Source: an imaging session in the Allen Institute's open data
# Seen but not reported: inhibitory neurons of visual cortex on a day of new images

By the rules of its task, this mouse did badly. It was meant to lick whenever a picture changed, and it did so for only 36 of 284 changes. Yet it plainly saw most of them. Running at about 45 cm/s, it would stop within half a second of a change, usually leave the spout alone, and set off again.

That habit pulls apart three things that normally arrive together: seeing a change, stopping, and collecting a reward. The inhibitory neurons of primary visual cortex treated the first two separately. They answered a change with a fast burst, whatever the mouse did next. They then sank well below their previous level, but only if the mouse stopped. Meanwhile the cells nearest the brain's surface lost over half of their sustained response to the new pictures, and a distinct minority became more active whenever a picture failed to appear.

## The circuit and the experiment

Inhibitory neurons set how strongly and when the excitatory cells of cortex can fire. Other work divides them into a few families. Parvalbumin cells inhibit cell bodies, somatostatin cells inhibit dendrites, and VIP cells mainly inhibit other inhibitory cells. Neurogliaform cells and their relatives, common in layer 1, spread slow inhibition where feedback from other areas arrives. In this 19-week-old male mouse, the calcium indicator jGCaMP8s was targeted to all of these families at once. Any family name given to the recorded cells below is therefore a guess.

The recording covered 614 cell bodies in eight planes, each 400 µm wide, from 34 to 294 µm deep. This is nominally layers 1 to 3. Each plane was imaged about 11 times a second. For one hour, a natural image flashed for a quarter of a second every three quarters of a second. It repeated several times and then changed to another of eight, and a lick 0.15 to 0.75 s later earned water. On 184 occasions a flash was omitted. Five minutes of grey screen came before and after. At this stage of the protocol, the eight images replace the set used in training.

Activity is given as ΔF/F, the percentage change in a cell's fluorescence. Some of that light comes from the surrounding mesh of axons and dendrites. Where this matters, a second, "strict" value shows what remains after subtracting the surrounding signal in full.

## The mouse brakes at changes it does not report

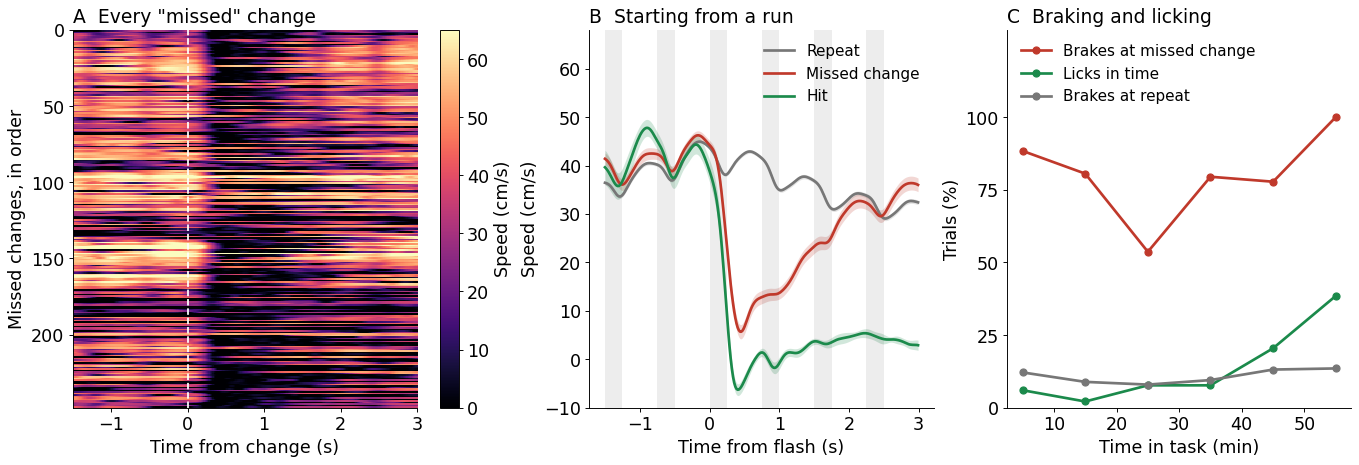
*Running around image changes. Grey bars mark flashes. Braking means losing more than half of a starting speed above 15 cm/s, measured 0.3 to 0.6 s after the flash.*

The mouse braked at 159 of the 204 missed changes that found it running, or 78%, ranging from 56% to 100% depending on the incoming image. It braked at only 11% of repeated flashes, and at 5 of 30 sham changes, when a change was scheduled but the image stayed the same. It was therefore responding to the picture and not just guessing the time. Slowing began about 0.13 s after the change and was deepest at 0.45 s.

Some misses were simply slow answers: 57 of the 248 were followed by a late lick. But the mouse still braked at 71% of the changes with no lick anywhere near them. Licking picked up late, from 6% of changes in the first 40 minutes to 29% in the last 20, and from 3% to 10% of repeats. Braking was there from the start.

Mice in this task typically stop running in order to lick (Garrett et al., 2020, eLife). The stop may thus be the first half of a learned action whose second half was withheld. It could also be an orienting reflex to unfamiliar pictures, although its persistence through the hour argues against simple startle. Either way, most misses here were not failures of vision.

## A change nearly doubles the response of inhibitory cells

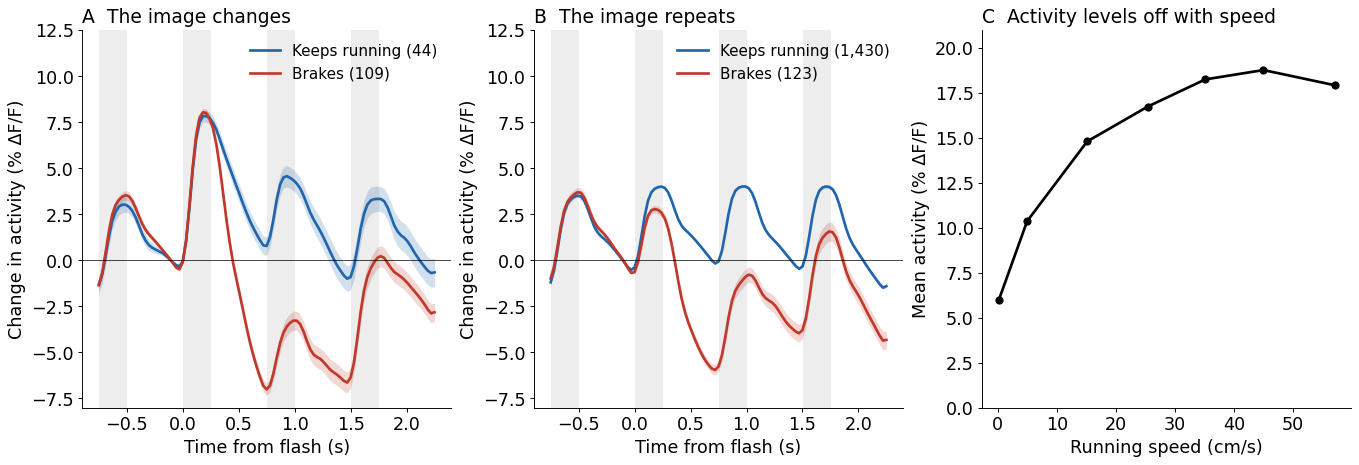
*Mean activity of all 614 cells. Panels A and B use only trials without licking, with trial counts in brackets, and zero is the level just before the flash. Shading is the standard error across trials.*

Repeated flashes excited 93% of the cells (strict: 69%), beginning about 50 ms after the image appeared. A changed image raised the mean response from 3.8% to 6.9% ΔF/F (strict: 2.1% to 4.2%). Two thirds of the cells responded significantly more to a change (strict: half), and only 5% responded less.

This burst came before the movement. Between about 50 and 140 ms, the population already told a change from a repeat with a score of 0.92, on a scale where 0.5 is chance and 1 is perfect. Running speed in that window scored 0.57. With activity up to about 225 ms, ten random cells scored 0.73, eighty scored 0.88 and all cells together 0.96, always on held-out trials.

The burst did not predict whether the mouse would stop. It measured 7.2% when the mouse braked and 7.2% when it ran on. It was also present on the 16 changes that found the mouse standing still. It was actually smaller on hits than on misses, 5.4% against 7.1%, but on hits the mouse was slower and often already braking. Allowing for time, image and speed before and during the burst removed more than half of the gap, leaving no reliable difference. Nothing here suggests that the mouse missed because this signal was weak.

The likely source is adaptation. Repetition weakens the inputs carrying one image, and a different image arrives through rested ones. Synaptic depression of this kind can solve the task in models (Hu et al., 2021, PLoS Computational Biology). A single skipped flash did not reproduce the effect. An unchanged image returning after an omission produced a rise of 6.8%, but from a lower starting level, and it peaked no higher than an ordinary repeat. A true change peaked about 4% ΔF/F higher. The mouse braked at only 30% of those returning flashes.

## The dip after a change belongs to the stop

On average, the burst was followed by more than a second of reduced activity. This looks like a circuit recovering from its own response, but it depended on the legs. Between 0.75 and 1.5 s after a change, activity lay 6.6% ΔF/F below its average over the preceding flash and gap if the mouse had braked, and 78% of cells fell significantly (strict: 62%). If the mouse kept running, activity lay 0.9% above that level and no cell fell significantly.

Stops without any change did much the same. When the mouse braked briefly at a repeated image, activity dropped by 4.1%. The cells that fell most in one kind of stop fell most in the other, with a correlation of 0.77 across cells.

The dip is thus most likely the withdrawal of a steady drive that accompanies running. Running raised activity in 86% of cells (strict: 78%). The mean level rose from 6% ΔF/F at rest to 15% at 10–20 cm/s and flattened near 18% above 30 cm/s. Forty random cells predicted 62% of the variance in speed. Activity trailed speed by 0.2 to 0.4 s, whereas an artefact of brain movement should be immediate. Cells that preferred rest were absent at 80 and 120 µm but made up 16% of the deepest plane (strict: 28%).

Running is known to excite VIP, somatostatin and parvalbumin cells alike during visual stimulation (Pakan et al., 2016, eLife). Differences between subtypes track their acetylcholine receptors (Bugeon et al., 2022, Nature). A plausible mechanism is that each stop briefly cuts a shared drive from modulatory and motor-related inputs. Excitatory cells were not recorded, so whether they gain from this lull in inhibition is unknown.

## Responses to the new images fade at two speeds

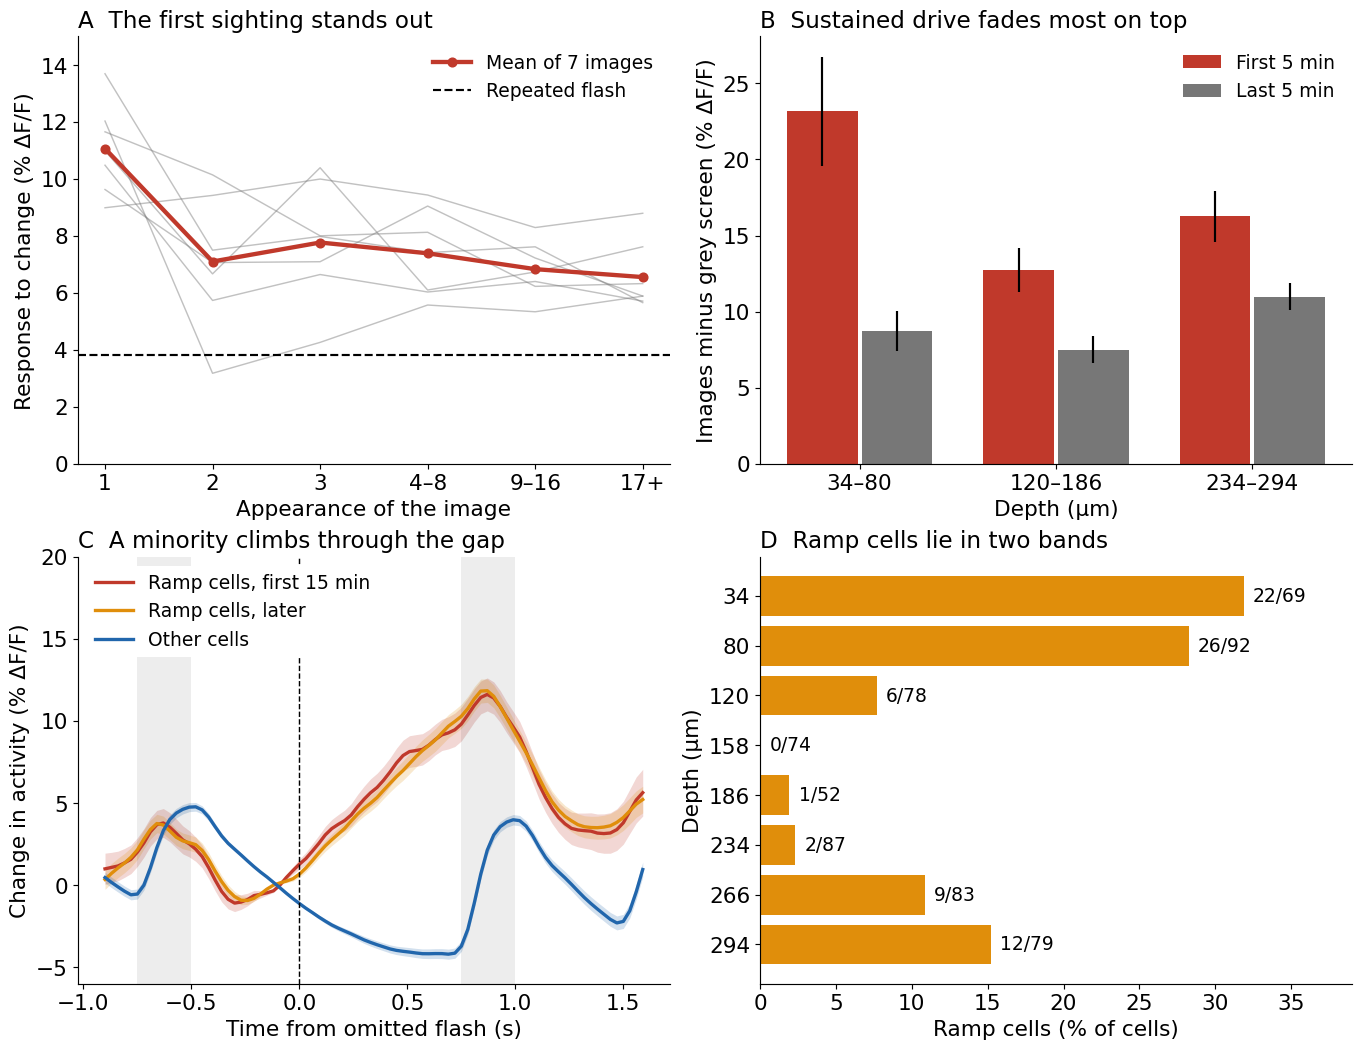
*A: grey lines are single images. B: running periods only, with standard errors across cells. C: ramp cells were picked on one half of the omissions and are shown on the other half.*

The first sighting of an image was special. Seven images made their first appearance as a change, all within two and a half minutes. They evoked a mean response of 11.1% ΔF/F. Their second appearances evoked 7.1%, already close to the 6.6% seen from the ninth appearance onward. Six of the seven showed this drop (strict: all seven). Free water accompanied four first sightings, but the other three gave equally large responses, from 10.5% to 13.7%. One run of flashes, lasting seconds, removed most of the extra response.

A slower decline depended on depth. In the first five minutes, the image stream held cells at 34–80 µm a mean 23% ΔF/F above their level on the grey screen. In the last five minutes it held them only 9% above, a loss of 62%, and the median cell went from 14% to 8%. The 120 µm plane faded in similar proportion. Cells at 234–294 µm went from 16% to 11%, a loss of 32%. These comparisons use only running periods and the adjacent stretch of grey screen.

The superficial decline was not steady. More than half of the response was gone within 15 minutes, and some of it returned in the last quarter of the hour, when the mouse was licking more. That return points to a role for arousal or engagement, though pupil size was not available. The focus also drifted by 7 to 11 µm, but the fade appeared both in superficial cells that grew brighter and in those that grew dimmer.

One guess is that the two declines have different sources. The fast one could be a memory for each image in the pathways that feed these cells. The slow one could be the waning of an alerting input to layer 1. With seven first sightings and no familiar images for comparison, this session cannot separate "never seen before" from "not yet seen today".

## Ramp cells are active from the first omissions

When a flash was omitted, 57% of cells declined. But 78 cells, or 13%, climbed through the gap until the next image turned them back (strict: 91 cells). The surrounding mesh showed no such rise around any cell.

These ramp cells lay in two bands. They made up 30% of cells at 34–80 µm and 13% at 266–294 µm, but only 3 of the 213 cells at 158–234 µm. The middle planes were not simply too noisy, since most of their cells showed a significant fall. The top and bottom planes were scanned in pairs, but the deep ramp cells were not leaked images of the cells above them.

In earlier work, VIP cells ramped strongly during omissions of familiar images and showed little activity when novel ones were omitted (Garrett et al., 2020). One might therefore expect ramps to emerge gradually here. They did not need to. Cells identified from the last 50 minutes rose, as a group, on 29 of the 30 omissions in the first ten. Across the four quarters of the hour, the ramp measured 8.7%, 7.7%, 7.5% and 10.4% ΔF/F, with no clear trend. The superficial population as a whole did shift in the expected direction, from a fall of 1.7% in the first quarter to a rise of 2.8% in the last.

The climb began about a quarter of a second before the missing flash was due, so its start cannot be a reaction to the omission. Electrical recordings in this task show similarly uninterrupted ramps (Nitzan and Buzsáki, 2025, Science Advances). The ramp was twice as large during running as at rest, 9.2% against 4.0%, but it did not require movement.

A likely mechanism is rebound from inhibition. Each image excites the majority, which suppresses the ramp cells, and these recover as the majority falls quiet. VIP cells are candidates, because high-contrast stimuli suppress them and they compete with somatostatin cells (Millman et al., 2020, eLife). A learned sense of the rhythm is not excluded. In the upper band the ramp steepened after the flash was due, and the rhythm itself was familiar from training.

## Weak preferences add up to a precise, largely stable image code

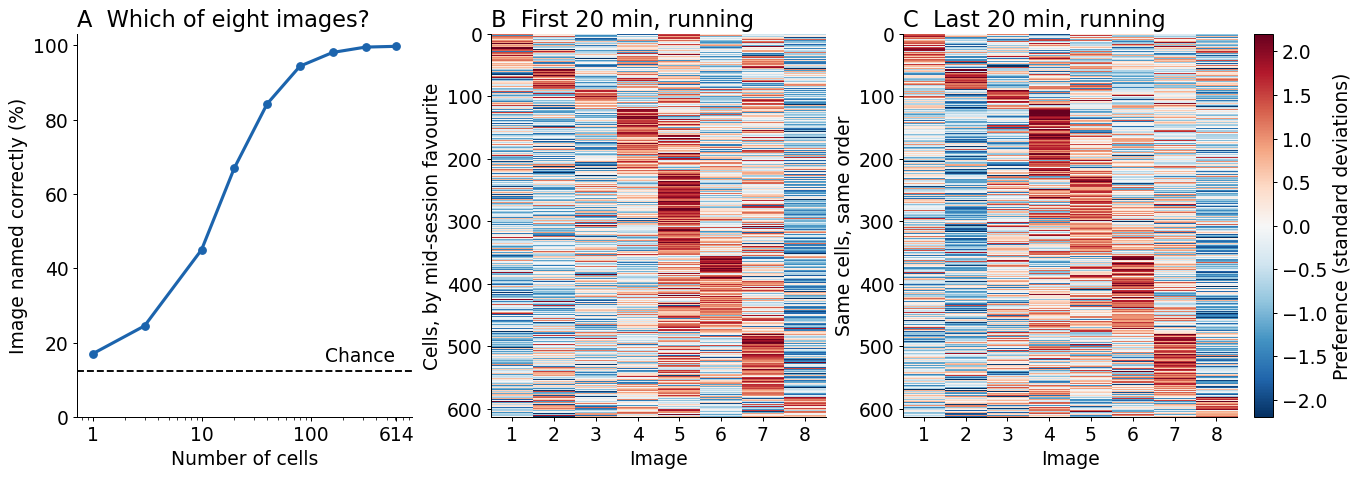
*A: accuracy on held-out flashes from random sets of cells. B and C: each row is one cell, and red marks the images that drive it most during running. Rows are ordered by each cell's favourite in the middle 20 minutes.*

Almost every cell, 98%, was more active during some images than others. The preferences were modest: image identity explained 12% of the median cell's flash-to-flash variance. Together they were decisive. From the third flash of an image onward, ten random cells named it correctly 45% of the time, against a chance level of 12.5%. Forty cells reached 84%, eighty 94% and the whole population over 99%, with or without the strict correction. Even the topmost plane carried this information, with forty of its cells reaching 84%.

The pattern was slow to turn over. After a change, it took about 0.85 s in deep cells and 1.55 s in superficial cells to move halfway from the old image to the new. This probably reflects lingering calcium more than a memory, since firing inferred from the fluorescence switched on the first flash. The immediate rise at a change already identified the new image 93% of the time.

Preferences moved only a little during the hour. Comparing running periods alone, because the mouse rested more late on, the median cell's profile across the eight images correlated at 0.75 between the first and last 20 minutes. Sampling noise alone would give 0.83. Forty percent of cells kept their favourite image, against 49% expected from noise. A readout built on the first 20 minutes was still 95% correct in the last 20.

Inhibitory cells are thought to pool input from many excitatory neighbours. Small biases in that pooling would give weak but distinct preferences. Uneven habituation to the new images, or a slow change of state, could then reorder close favourites while leaving the overall patterns easy to tell apart.

## One shared fluctuation, with little sign of separate teams

Beyond their responses to the images, the cells rose and fell together. The mean correlation between pairs was 0.23 (strict: 0.14). A single fluctuation carried 28% of this remaining variance, and 96% of cells followed it in the same direction. Running explained 69% of that fluctuation. With running accounted for, pairs still correlated at 0.11 (strict: 0.06), against zero for time-shifted traces.

Sideways distance mattered little. Cells in different planes correlated at 0.12 when less than 50 µm apart sideways, and at 0.09 when more than 300 µm apart. Pairs that were coupled during the task tended to stay coupled on the grey screen, with a correlation of 0.57 between the two patterns. Cells seen twice cannot explain this, as only three overlapping pairs in neighbouring planes were similar enough to be suspects.

The population did not divide into sharp, repeatable groups, but depth mattered. The upper ramp cells correlated at 0.22 with each other and at only 0.09 with the deep ramp cells. Their non-ramping neighbours showed much the same contrast, 0.20 against 0.09, so tighter coupling is a general feature of the superficial cells. The broad coupling probably comes from common input related to arousal or to movements that were not measured.

## What this session adds

In this one mouse, inhibition in the upper visual cortex combined a fast, image-specific visual signal with a large and nearly global signal of locomotion. A change of picture moved the two in opposite directions, a fraction of a second apart. An average over trials would suggest a single response with an excited and a suppressed phase, but the second phase was tied to the animal's own stop. The change signal was at full strength on trials scored as failures, which suggests that the obstacle to licking lay beyond this stage of vision.

